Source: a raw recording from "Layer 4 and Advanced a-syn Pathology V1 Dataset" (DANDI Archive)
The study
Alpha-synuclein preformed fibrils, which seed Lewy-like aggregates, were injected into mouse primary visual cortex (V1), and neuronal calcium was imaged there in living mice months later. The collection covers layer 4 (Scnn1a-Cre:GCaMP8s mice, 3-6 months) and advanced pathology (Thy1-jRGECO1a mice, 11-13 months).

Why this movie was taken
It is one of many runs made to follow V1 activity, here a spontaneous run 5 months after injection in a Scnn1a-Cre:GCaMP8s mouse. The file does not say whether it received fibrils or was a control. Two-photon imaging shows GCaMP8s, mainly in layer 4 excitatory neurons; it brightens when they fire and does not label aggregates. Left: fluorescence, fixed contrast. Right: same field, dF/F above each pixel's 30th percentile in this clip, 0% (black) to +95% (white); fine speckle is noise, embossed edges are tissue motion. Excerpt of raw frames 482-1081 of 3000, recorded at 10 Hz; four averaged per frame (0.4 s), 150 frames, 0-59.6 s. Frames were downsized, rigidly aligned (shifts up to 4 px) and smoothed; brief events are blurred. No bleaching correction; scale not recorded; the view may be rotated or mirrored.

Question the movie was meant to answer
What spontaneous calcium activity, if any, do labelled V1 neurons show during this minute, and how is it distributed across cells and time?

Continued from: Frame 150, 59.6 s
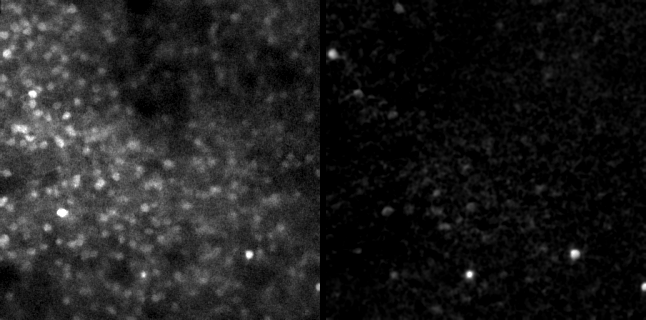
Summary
Layer 4 excitatory neurons of V1 receive thalamic input and excite one another under inhibitory restraint. When they spike, calcium enters and GCaMP8s brightens. With no stimulus programmed, a small, changing subset was active: about 3% of some 350 detected somata were strongly raised at a typical moment, and at most about 7%. About ten neurons were modestly active at 0 s, and one upper-cluster cell fired from 9.6 s for several seconds. About two dozen cells rose together at 13.2-13.6 s, led by the brightest lower-cluster cell, whose bout lasted to about 19.6 s. Another set of about twenty joined at 23.6-24.8 s. The tissue then shifted, most strongly from 26.8 to 30.4 s, as activity subsided toward 32 s. The isolated neuron was active at the start, from about 31 to 46 s, and again from 54 s. A neuron at the field's edge, dim at first, was bright from about 29 to 40 s and again from 51 s. Another shift at 40.4-41.2 s coincided with the end of several bouts. Central and inner-border neurons led around 47-57 s, and a soma beyond the lower cluster took over by 57.6 s. Bouts outlasting one transient probably reflect repeated spiking.

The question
The movie answers partly. Labelled neurons show clear spontaneous calcium rises that are sparse, staggered, mainly somatic and often last seconds. Loose co-activation is best seen at 13.6 and 24.8 s, when about two dozen scattered cells rise and almost none falls. At 26.4 s rises and falls are mixed, so movement contributes there. Strongly active cells vary together more than chance would predict, but some of that comes from changes of focal plane. No network-wide somatic burst occurs. Diffuse haze has more than one source: at 9.6 and 11.6 s the soma pattern hardly changes, which favours neuropil calcium, whereas at 26.0-26.4 and 40.4-40.8 s the tissue clearly moved. Coherent neuropil fluctuation with weakly coupled somata is known in V1 (PMC5519560). Spike counts, fine synchrony and weak events remain unresolved, and cells active for most of the clip could look silent against a 30th-percentile baseline. In another cortical area, fibril seeding raised spontaneous activity and synchrony nine months later (PMC8643497), but treatment status is unknown here, so no alpha-synuclein effect can be inferred.

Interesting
First, the isolated neuron alternates between seconds-long activity and near-baseline calcium, and the edge neuron between strong and weak signal. Intermittent thalamic or state-linked drive could cause this. Locomotion alone is not an obvious cause, because layer 4 excitatory neurons respond to it little in darkness (PMC5030095), and the lighting is unknown. I am fairly sure of the bouts but unsure of the cause; pupil and running records, with targeted electrical recording, would test it.

Second, activity seems to favour one part of the cluster for seconds, notably the lower part around 24.8 s. These neurons may share inputs or connections. My confidence is low to moderate, since the active set also changes at the tissue shifts near 26.4, 30.8 and 40.8 s. Neuropil-subtracted correlations across all 3000 frames, excluding frames with focal shifts and compared with shuffled data, would test whether the same groups recur.

Third, the brightest lower-cluster cell keeps high fluorescence throughout yet shows only one clear strong bout. At its onset the rim lit before the centre, which suggests indicator in the nucleus. Injured, calcium-loaded neurons can accumulate GCaMP in the nucleus, but in slices such filled cells did not take part in network activity (PMC11232372), whereas this one fires. It may simply hold much indicator. A calcium-independent marker or lifetime imaging, followed by aggregate staining, could separate these.

